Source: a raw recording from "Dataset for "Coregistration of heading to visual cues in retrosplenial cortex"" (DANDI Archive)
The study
Awake mice are head-fixed under a two-photon microscope in a round, air-floated chamber with visual cues on its wall. Calcium activity is imaged in posterior dysgranular retrosplenial cortex to ask how this area relates the sense of heading to visual landmarks.

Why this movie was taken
It is one of many recordings made while heading relative to the wall changes. Here a motor turns wall and floor around male mouse SKKS081; the wall has one black cue on a noise pattern (first rotation block, lit according to the protocol). Excitatory neurons express GCaMP6s (Emx1-Cre), which brightens when calcium rises with firing. Left: fluorescence. Right: dF/F against each pixel's 25th percentile in the clip, black -18.6% to white +136.6%. 150 frames, 0.4 s apart, 0 to 59.6 s (timed at 10 raw frames/s as in the paper; the file states about 20). Pixels 2.18 µm. Heading starts at 172°; full turns end at 11.2, 23.6, 35.8 and 48.5 s. Cue position was not recorded. Four raw frames are averaged per frame, so brief events are blurred. Sideways motion is corrected; focus shifts remain and can change the whole field. The clip is an excerpt and may be uneventful.

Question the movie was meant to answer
Does the activity of individual neurons vary with heading relative to the chamber, and does any such relation repeat from turn to turn?

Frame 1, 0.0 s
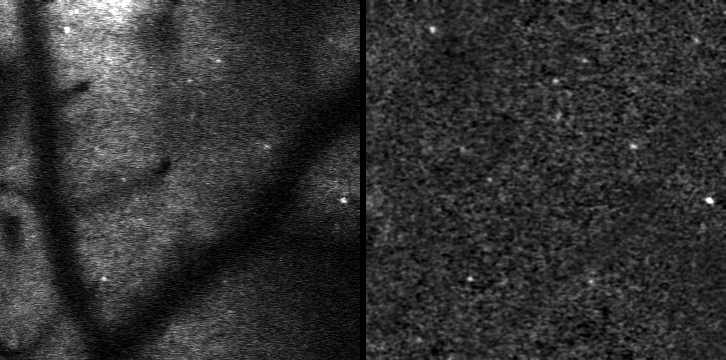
Excitatory neurons of posterior dysgranular retrosplenial cortex are imaged here in an awake mouse, fed by the vessels whose absorption casts the broad dark branches across the field. In other work, this area receives visual cortical input and head-direction signals from the anterior thalamus, and is thought to tie landmarks to the sense of heading. Because the head stays fixed while wall and floor turn, the semicircular canals should report no rotation, so heading-related firing would have to come largely from the visual scene, perhaps with floor-driven locomotor cues. The experiment asks whether a neuron fires at the same heading on each turn. At about 12 s per turn (roughly 30° per second), the slow decay of GCaMP6s will stretch each response over tens of degrees.

At 172°, activity is sparse: roughly ten compact, probably soma-sized spots exceed their own baseline, the strongest beyond the large oblique vessel, with others scattered between the vessels. These cells have probably fired within the last second or two, while most of the population and the diffuse neuropil stay near baseline. The active cells do not form one cluster, but a single moment cannot tell heading tuning from spontaneous firing.

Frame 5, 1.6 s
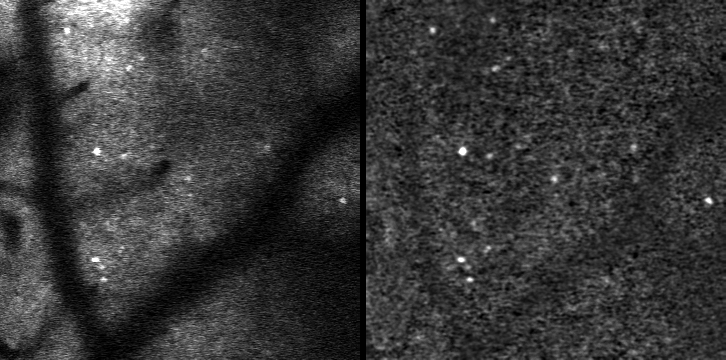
More neurons become active as the chamber turns about 50° from its starting heading, and a shared rise begins beneath the cell-specific changes. Between the upright vessel and the small oblique branch, one neuron brightens at 0.4 s, dips at 0.8 s, then becomes the strongest transient here by 1.2 s and stays strong, which probably reflects a burst or successive spikes whose calcium adds up. Nearer the vessel junction, a second cell is weak at 1.2 s and strong at 1.6 s. The cell just beside it, already active at the start, is nearly lost at 0.4 s and returns by 1.2 s; that frame matches the usual tissue texture least well, so a small focus shift may contribute. The neuron beyond the large oblique vessel stays active throughout, while several weaker cells fade.

The diffuse signal between cells also climbs across the field by 1.2-1.6 s, most below the small oblique branch, while the vessels stay dark. Because neuropil calcium comes from many axons and dendrites, this suggests a common drive reaching the whole patch, perhaps arousal or locomotion, neither of which is recorded here. The staggered bursts on top could reflect different preferred headings or spontaneous firing.

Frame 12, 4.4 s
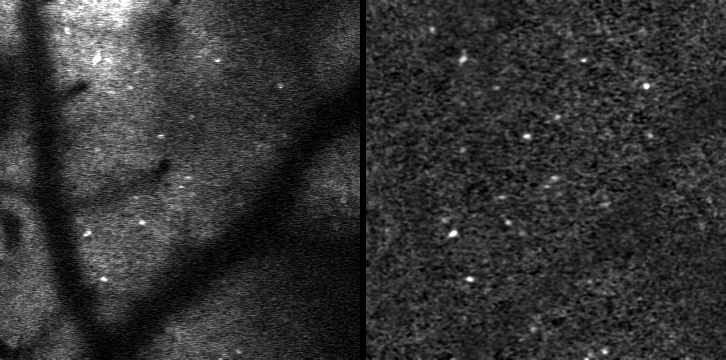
A field-wide rise in activity peaks and subsides while the active set turns over, as the chamber goes from about 50° to 148° past its start. The diffuse signal is highest at 2.0 s, when tissue in every part of the field is roughly 5-17% brighter than at the start, and has settled by 4.4 s; the vessels stay dark and keep their outlines, so neuropil calcium explains this better than a large focus change. The number of active spots roughly triples to nearly 50 by 2.0-3.2 s, then falls back.

The neuron between the upright vessel and the small oblique branch stays strong to about 3.2 s and is well down by 4.4 s, a decline that fits GCaMP6s decay after firing ends. The neuron beyond the large vessel dims from 2.4 s. Near the vessel junction, one of the two cells fades over about 1.2 s from 2.4 s while its neighbour stays bright. Others take over at different times: a cell by the small branch's tip at 2.0 s, two above the junction by 3.2 s, one in the brightest tissue by 3.6 s, and two between there and the large vessel by 4.0-4.4 s. No wave spreads between them. Staggered onsets fit differing heading preferences, but one turn cannot exclude chance.

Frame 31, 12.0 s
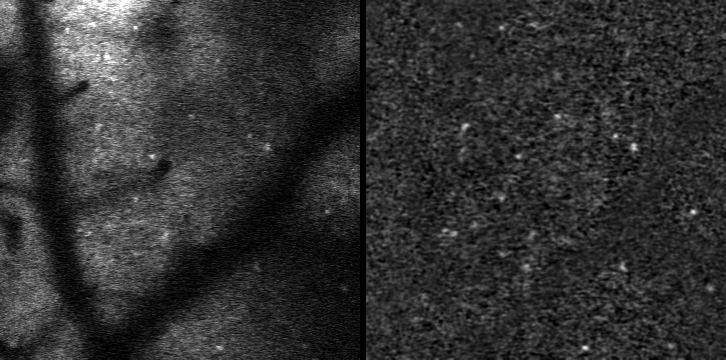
The first full turn ends at 11.2 s, with activity handed among scattered neurons rather than rising across the field. At about 180°, two cells beyond the large vessel and a pair toward its lower bank are active, but activity as a whole thins to its lowest since the start at 6.0 s (about 200°). By 6.8 s (about 220°) two others brighten: one between the upright vessel and the small branch, the other beside the large vessel. The first weakens by 8.0 s, is strong from 8.4 to 10.8 s (about 272-350°), then falls by 12.0 s.

Some cells fire more than once per turn. The cell above the junction, strong at 4.4 s, nears baseline by 6.8 s and is strong again at 9.6-10.0 s, roughly 170° later, at the same spot in the tissue. That could mean two preferred directions or firing unrelated to heading. Its neighbour declines steadily from 4.4 to 6.0 s, as calcium clears, and is strong again at 6.8 s, so it has probably fired anew.

At 12.0 s, about 29° into turn two, activity is weaker. Several active spots match cells seen at quite different headings, so reliable tuning is not yet evident.

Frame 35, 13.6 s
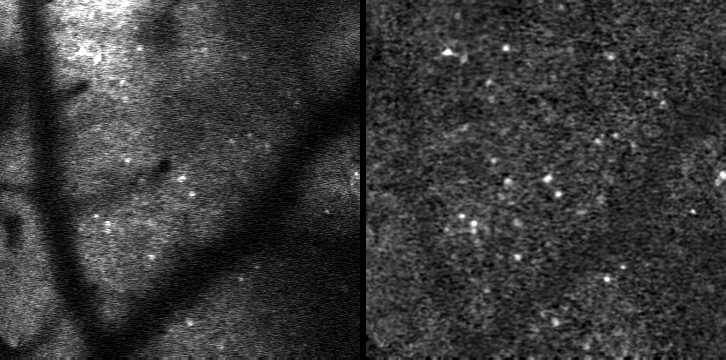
Activity builds quickly across the patch as the chamber turns from about 29° to 76° past its start: active spots roughly double, and from 13.2 s the diffuse signal climbs with them. Two neurons beside the upright vessel strengthen by 12.8 s, then largely disappear by 13.6 s as closely neighbouring cells appear and brighten. Just past the small oblique branch's tip, two more rise from 12.8-13.2 s to strong signals at 13.6 s, as accumulating calcium would. In the brightest tissue and beyond the large vessel, other cells appear abruptly at 13.6 s.

The small vessel tips and branch keep their outlines, so a large focus shift is unlikely, although a small one could still exaggerate the fastest loss, a drop of about two-thirds in 0.4 s. Near-simultaneous recruitment with rising neuropil points to a shared input, perhaps arousal or locomotion, added to whatever each neuron signals. A cell by the branch tip was also active at about 66° in turn one, but it lay roughly 95 µm from these two, so they are different neurons and this is not a repeat.

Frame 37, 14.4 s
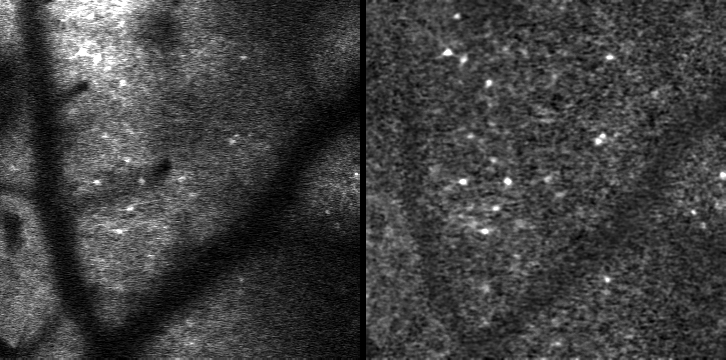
The shared rise reaches its peak as the chamber turns from about 76° to 104° into turn two. At 14.4 s every part of the field is about 7-17% brighter than at 11-12 s, more than 50 cells are active, and the vessels stand out darker only because the tissue around them has brightened. The branch and vessel tips keep their shape, so increased firing and neuropil calcium explain this better than a change of plane. A similar surge came at about 66° in turn one, so it could be tied to heading or to a state such as arousal.

Single cells still come and go within it. The two cells past the small branch's tip weaken to about half their peak by 14.4 s, a loss within the range of GCaMP6s decay (mean half-decay about 0.4-0.65 s in mouse cortex, PMC4177405). The closely spaced cells beside the upright vessel are lost by 14.4 s, while two others appear nearby. A cell just beside the small branch, one below the brightest tissue, and a close pair toward the large vessel strengthen over both steps, and cells in the brightest tissue and beyond the large vessel persist.

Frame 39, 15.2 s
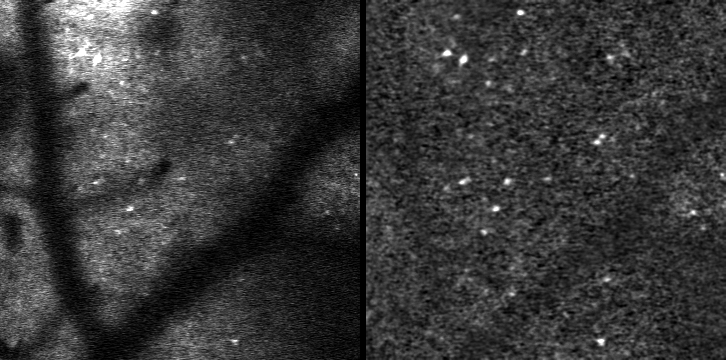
The shared surge subsides while a few neurons take over, as the chamber turns from about 104° to 129° into turn two. Diffuse signal falls step by step across the field, and the cell below the brightest tissue, the close pair toward the large vessel and several cells around the lower small branch dim with it. Graded loss over 0.8 s fits firing that has eased and calcium being cleared, from cells and neuropil together.

Against that decline, one neuron in the brightest tissue strengthens at each step beside its steadily active close neighbour, and a cell near the round dark patch goes from weak at 14.8 s to strong at 15.2 s; both fit renewed spiking. Another, far beyond the large vessel, is strong only from 15.2 s.

The strengthening bright-tissue neuron sits in the same place as one active from about 119° in turn one, so the same cell is firing at an overlapping heading on both turns. Two turns still cannot exclude chance.

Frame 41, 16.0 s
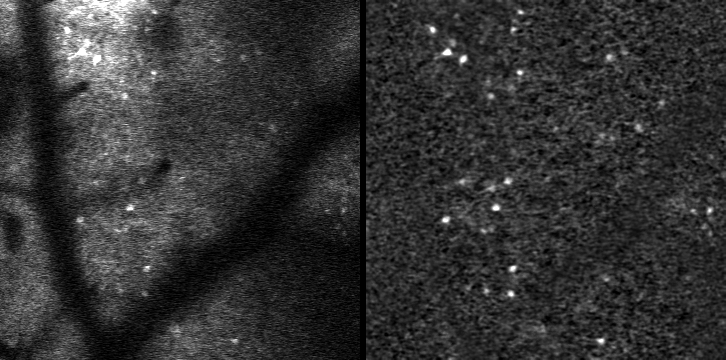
A new set of neurons joins a few persistent ones as the chamber turns from about 129° to 149° into turn two, while the diffuse signal continues to fall. Above the vessel junction, one cell goes from near baseline to strong by 15.6 s, while its neighbour, faint at first, rises more gradually; both are still strong at 16.0 s. A cell beside the upright vessel and another at the edge of the brightest tissue also build over both steps, as continued spiking would produce. Meanwhile the close pair toward the large vessel and a cell along the small branch fade, and the bright-tissue pair stays active. The vessel tips look stable, so a focus shift explains this mix poorly.

The far cell that appeared at 15.2 s, beyond the large vessel, is still active at 16.0 s, so it was a genuine firing event. A cell above the junction was also strong at about 148° in turn one, but it lay well over 100 µm from these two; they are different neurons and do not show a repeat.

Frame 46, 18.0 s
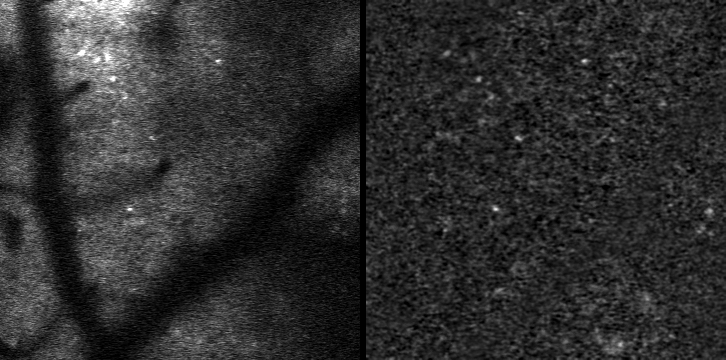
Activity in this patch of retrosplenial cortex thins out as the chamber turns from about 149° to 202° into turn two, and the diffuse signal drops to its lowest since the surge began. The bright-tissue pair dims stepwise over about 2 s, as expected when firing stops and calcium is cleared. The cells above the vessel junction lose most of their signal by 16.8 s, and the one beside the upright vessel dwindles by 17.2 s. One neuron just below the small oblique branch outlasts them, strongest at 16.4-16.8 s and still visible at 18.0 s, so it probably kept firing longer.

A few weaker cells join: one below the brightest tissue and another above the small branch, both from 17.2 s. Beyond the large vessel's lower bank, faint spots appear at 17.2 s (about 180°) and give way to diffuse signal, perhaps neuropil or defocused cells. Such faint, shifting signal is weak evidence of a repeat. The thinning itself falls near the heading of turn one's quietest moment (about 200°), which could be a repeat of low activity or coincidence.

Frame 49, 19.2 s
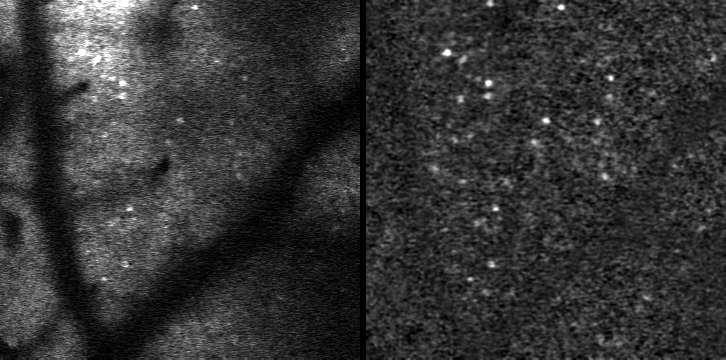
Activity recovers from the lull as the chamber turns from about 202° to 223° into turn two: active spots double and the diffuse signal rises again, though less than in the surge at 14.4 s. In the brightest tissue, one of the pair that had faded goes from faint to strong by 18.4 s and stays strong, while below it two close neighbours emerge at 18.8 s. One of these intensifies by 19.2 s as the adjacent, previously active cell fades, so part of the gain is cell by cell. The neuron just below the small oblique branch holds steady, as sustained firing would produce.

Several others, including one between the brightest tissue and the branch tip and one above the vessel junction, appear together at 18.8 s, as a shared input would produce. A spot beyond the large vessel, strong at 18.4 s, has halved by 18.8 s, so cells are not affected equally.

A cell toward the large vessel strengthens to about 216°, near the heading at which one was active in that region in turn one, but the two lie roughly 90 µm apart and are different neurons.

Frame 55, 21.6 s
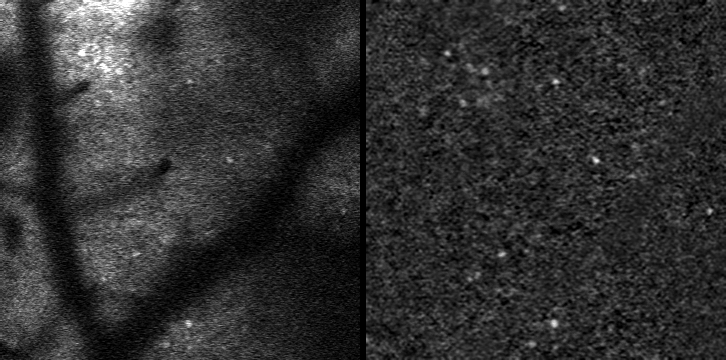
Activity passes to another set of neurons and then thins as the chamber turns from about 223° to 298° into turn two. Of the close pair below the brightest tissue, one cell leads and the other overtakes it by 20.0 s; both fade by 21.2 s. A cell toward the large vessel goes from faint at 19.6 s to strong by 20.0-20.4 s, then dims gradually, as expected for a burst followed by calcium clearance. Another, beyond the large vessel's lower bank, appears at 20.8 s and persists. The cell below the small branch drops by 19.6 s.

A second, smaller rise in the diffuse signal peaks at 20.4-20.8 s, and its decline by 21.6 s accompanies the weakening of many cells together, which suggests a shared input easing off.

Two cells above the junction are strong around 245-285°; one of them is nearly gone by 298°, the other weaker. The one nearer the junction sits exactly where a cell was strong at about 223-246° in turn one, so it has fired at overlapping headings on two turns, although in turn one it was active over most of the circle.

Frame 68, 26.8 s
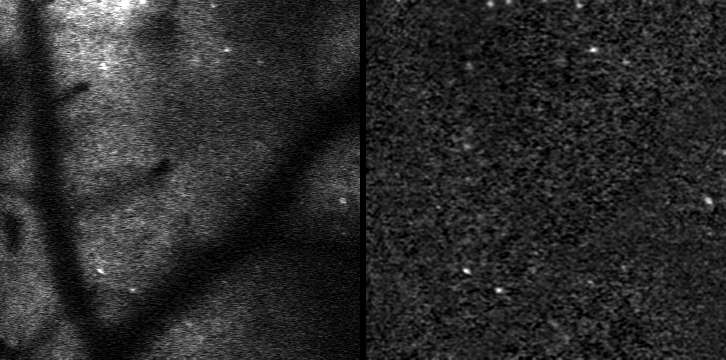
As the chamber finishes turn two and goes to about 91° of turn three, one pair of neurons holds its activity while most others fire briefly. Two cells just above the vessel junction appear by 24.0 s (about 13°), and both are strong from 26.0 to 26.8 s, as continued firing would produce. A pair near the junction was active over similar headings in turn one, but those cells lie beside these rather than on them, so this is not a repeat by the same neurons.

The cells active at 21.6 s fade over about a second as the shared diffuse signal falls away, leaving few active by 22.4 s; calcium clearance after a common drive eases can explain this without a focus shift. A bright-tissue neuron peaks then and weakens by 23.2 s, while one beside the upper upright vessel peaks at 23.2 s and fades by 24.0 s.

Beyond the large vessel's lower bank, a neuron is strong at 24.4 s (about 24°). Farther along that bank, the cell that fired around 272-324° in turn two is active again at 25.6-27.2 s (about 60-101°), overlapping the 52-103° at which it also fired in turn two: a genuine same-cell repeat, though with a second, nearly opposite response.

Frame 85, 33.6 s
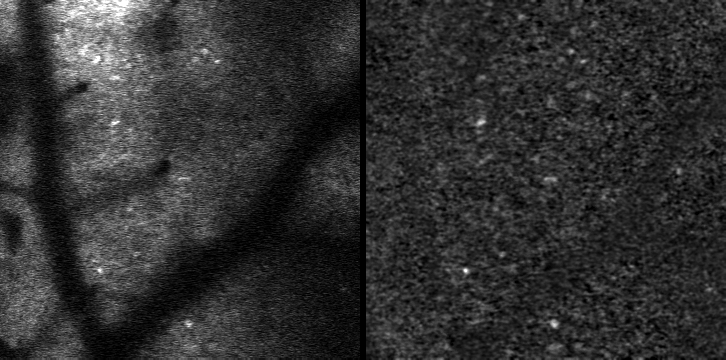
Activity thins, then recovers in other neurons as the chamber turns from about 91° to 289° into turn three. The junction pair fades by 28.0 s and is lost by 29.2 s (about 161°), and very few cells are active at 29.6 s (about 173°), as in the lulls near 200° in turns one and two. Farther above the junction, one neuron is strong from 30.0 to 32.4 s (about 185-250°) and mostly faded by 33.6 s, probably continued firing followed by calcium clearance; the same cell fired at about 245-311° in turn two. Near the round dark patch, one cell strengthens to 31.2 s, then its close neighbour is stronger at 32.0-32.4 s.

One of the junction pair returns at 32.4-33.6 s (about 250-289°), roughly half a turn after its earlier peak; a single cue does not simply predict such a double response. Beyond the large vessel's lower bank, a cell is active from about 237° to 317°, strongest near 275°. It is the same neuron that was active at 272-324° in turn two, so this heading repeats across two turns. Like the junction cell, it has also fired about half a turn away. Spots stretched into streaks at 33.6 s suggest brain movement, so that frame's new, weaker signals are uncertain.

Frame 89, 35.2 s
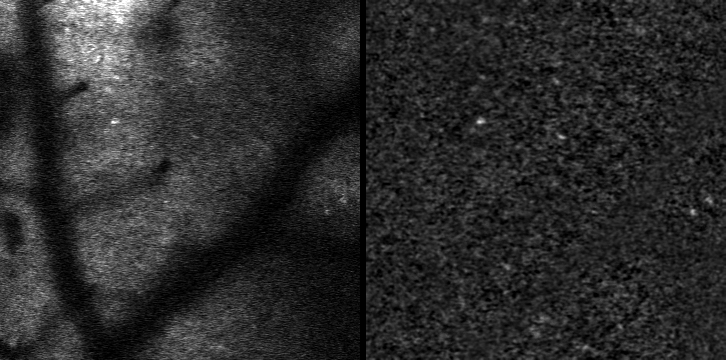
One neuron, between the upright vessel and the small oblique branch, dominates as the chamber turns from about 289° to 342° into turn three. Weak and streaked at 33.6 s, it is compact and very strong at 34.0-34.8 s (about 302-329°), then fades by 35.2 s. This fits a burst followed by calcium clearance and suggests that its uncertain 33.6 s signal was real, though recovery from brain movement may exaggerate the rise. A neuron in this area was strong near 272-350° in turn one, but it lies about 36 µm away, so the two are different cells and this is not a repeat.

A brief, small rise in diffuse signal accompanies the burst at 33.6-34.0 s across the field, then most other cells fall quiet. The remaining junction-pair cell fades step by step from 33.2 s; a neighbour appears at 34.0 s and weakens by 35.2 s. Beyond the large vessel, two cells appear from 34.4-34.8 s; both persist, so the decline is not uniform.

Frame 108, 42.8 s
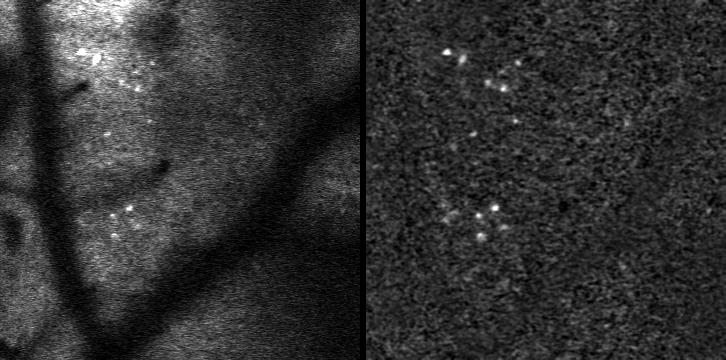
Firing passes through several sparse sets of neurons and ends in a denser co-active set, as the chamber goes from about 342° of turn three to 202° of turn four. A neuron beyond the large vessel's lower bank is active from 36.4 s and strongest at 37.2-37.6 s (about 42-53°). It is the cell that fired at about 24° in turn three, a near repeat. One beside the upright vessel, below the small oblique branch, and one beyond the large vessel switch on at 37.2 s and fade over the next 3-4 s. Between the branch tip and the brightest tissue, a cell is strongest at 38.8 s; it had fired around 220-280° in turn two. One below the round dark patch is strongest at 41.2-41.6 s.

Activity is then at its lowest in this turn at 42.0 s (about 187°), close to the lulls at 173-202° in the earlier turns. Only 0.8 s later, cells in the brightest tissue and below the small branch are active together while those beyond the large vessel stay quiet; shared input could explain this. Several of them, including the bright-tissue pair and the cell below the branch, are the same neurons that fired near 209-223° in turn two, so this set partly repeats, without a clear match in turn three.

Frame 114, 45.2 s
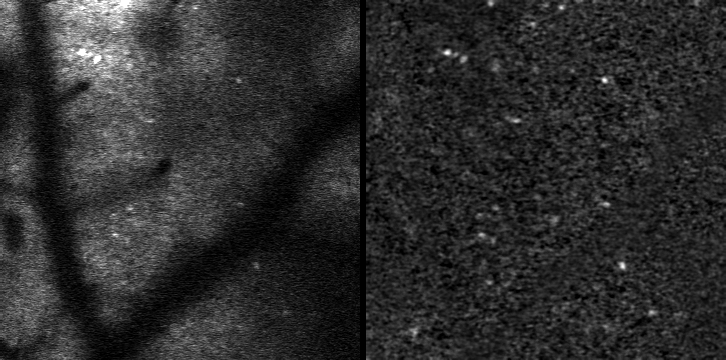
The dense set of co-active neurons breaks up and activity shifts partly toward the large vessel as the chamber turns from about 202° to 261° into turn four. The number of active cells first peaks at 44.0 s (about 226°). The cells below the small oblique branch stay strong to 43.2 s, then most weaken; the brightest dims over about 2 s, as expected when firing stops and calcium is cleared. A cell above the branch appears abruptly at 43.2 s and fades by 44.4 s, probably after one burst.

In the brightest tissue, a tight group stays active, overlapping headings at which its members also fired in turn two, but which member is strongest changes within 0.4 s, so small focus shifts may add to cell-by-cell firing.

Between the round dark patch and the large vessel, a neuron builds from 44.4 to 45.2 s. Across the large vessel, near its lower bank, another is active from 44.0 s and strongest at 45.2 s (about 261°). It is not the bank cell that fired near 275-285° in turns two and three: it lies almost 200 µm away, and that cell is silent now. The earlier repeat therefore misses this turn so far.

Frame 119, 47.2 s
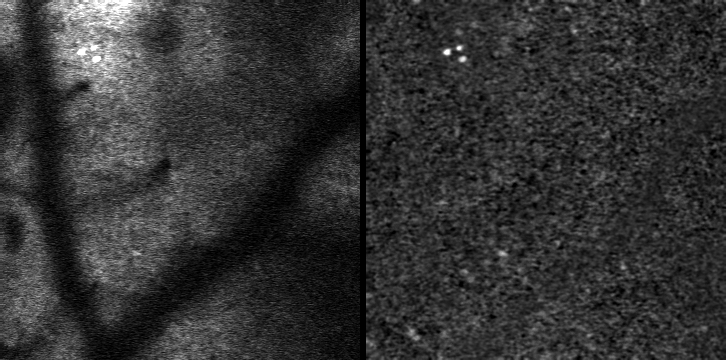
Activity narrows to a small group in the brightest tissue as the chamber turns from about 261° to 322° in turn four. Two cells there stay active, one brightening again by 46.0 s, and a third close neighbour emerges at 46.8 s and is strong at 47.2 s. The group has now been active since about 202°, too long for one burst's decay, so firing probably continues. In turn two the same pair was active from about 76° to beyond 220°, so its firing is broad and shifted between turns, which argues against narrow, stable tuning.

Cells below the small oblique branch fade by 46.0 s, and the one between the round dark patch and the large vessel fades by 46.8 s. The neuron across the large vessel near its lower bank is still visible to 46.0-46.4 s and then dims. The other lower-bank cell, which fired at 272-324° in turn two and 237-317° in turn three, stays silent through the same headings now, so its response is not present on every turn.

Above the junction, a cell appears at 46.8 s (about 308°). It sits where one fired at 245-311° in turn two and 173-288° in turn three, so the same neuron has now fired at different, partly overlapping headings.

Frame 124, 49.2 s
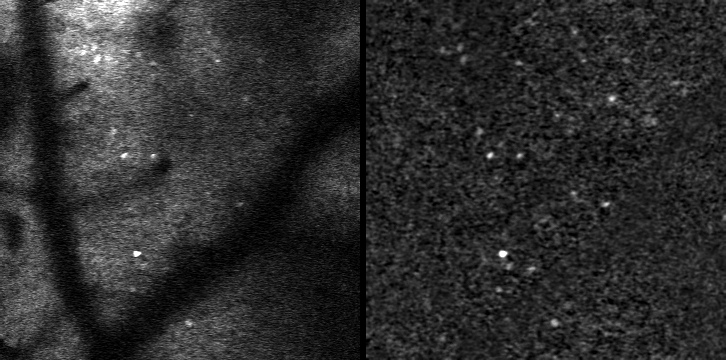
Firing spreads from the bright-tissue group to a scattered set of neurons as the chamber goes from about 322° of turn four to about 21° of turn five, and a brief shared rise leads it. At 47.6 s the diffuse signal jumps across the whole field to its highest since turn two, then falls by 48.4 s. Earlier surges came at about 66° and 104°, this one near 335°, so it is not tied to one heading; arousal or movement may drive it.

The bright-tissue group declines unevenly: one cell weakens at 47.6 s, is nearly lost at 48.0 s and partly returns at 48.8 s, where focus may contribute. Below the short upper branch one cell peaks at 48.0 s, and two others toward the longer branch take over at 48.4 and 48.8 s. These staggered peaks favour separate firing.

Above the vessel junction, two close neighbours trade dominance: the lower is stronger at 48.0 s, the upper from 48.8 s. They are not the cells that formed the junction pairs early in turns one and three, so no repeat is shown. Beyond the large vessel's lower bank, the cell known from turns two and three reappears at 48.8 s (about 10°), somewhat before its earlier 52-103° range.

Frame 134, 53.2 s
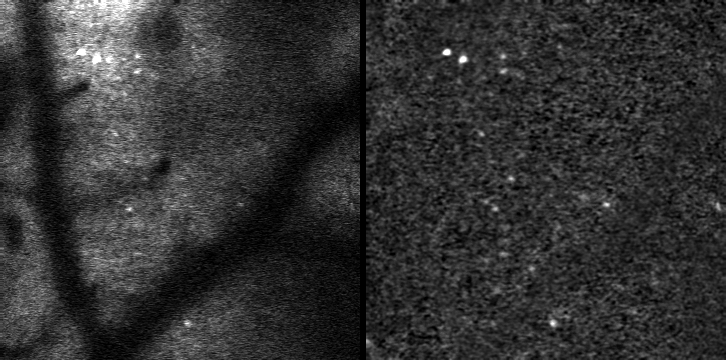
Firing narrows from a scattered set to a close pair in the brightest tissue as the chamber turns from about 21° to 134° into turn five. Both cells of the pair are active at 50.4 s and weak by 51.2 s. One is strong again by 52.0 s, and the other rises from near baseline at 52.4 s to strong at 53.2 s. These are the neurons that were co-active at about 76-149° in turn two, and one of them also fired from about 119° in turn one, so this heading range recurs for that cell on three turns. It is not exclusive, because both also fired well past 202° in turn four.

Beside the large vessel, one cell gives way to a close neighbour and returns, so the focal plane may have shifted slightly and come back. The upper junction cell stays strong to 52.4 s (about 111°), probably through continued firing, then fades over 0.8 s at a rate compatible with GCaMP6s decay. It had fired at about 245-311° and 173-288° in turns two and three, so its long activity from 308° through 111° shows no stable preferred heading.

The cell beyond the large vessel's lower bank is active through most of this span, covering and exceeding the 52-103° at which it fired in turns two and three.

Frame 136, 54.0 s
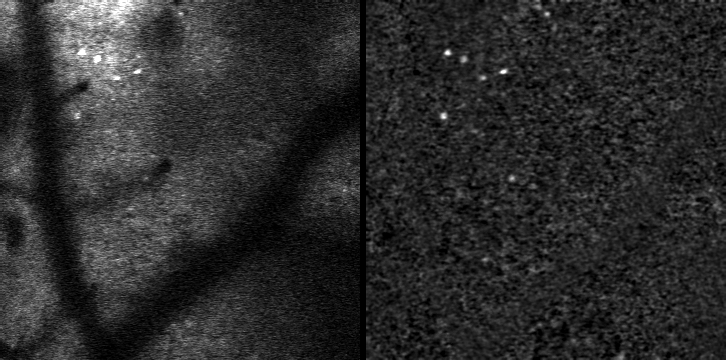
Activity becomes more confined to the brightest tissue and the strip beside the upright vessel as the chamber turns from about 134° to 160° into turn five. Of the bright-tissue pair, one neuron stays strong and dims slightly, while the other fades step by step to just over half by 54.0 s, as calcium clearance would produce. At 53.6 s two neighbours below them brighten, one strongly, and a cell beside the upright vessel under the short upper branch switches on. All three persist at 54.0 s, as real calcium signals would.

Meanwhile the cells below the small oblique branch, beside the large vessel and beyond its lower bank fade or vanish, and the diffuse signal falls too, so activity is dropping toward another lull at a heading close to those of earlier turns. The branch and vessel tips keep their outlines, so a large shift of plane is unlikely.

The cell under the short upper branch is the one that fired at about 348° late in turn four, almost half a turn away. Its two responses therefore do not repeat at one heading.

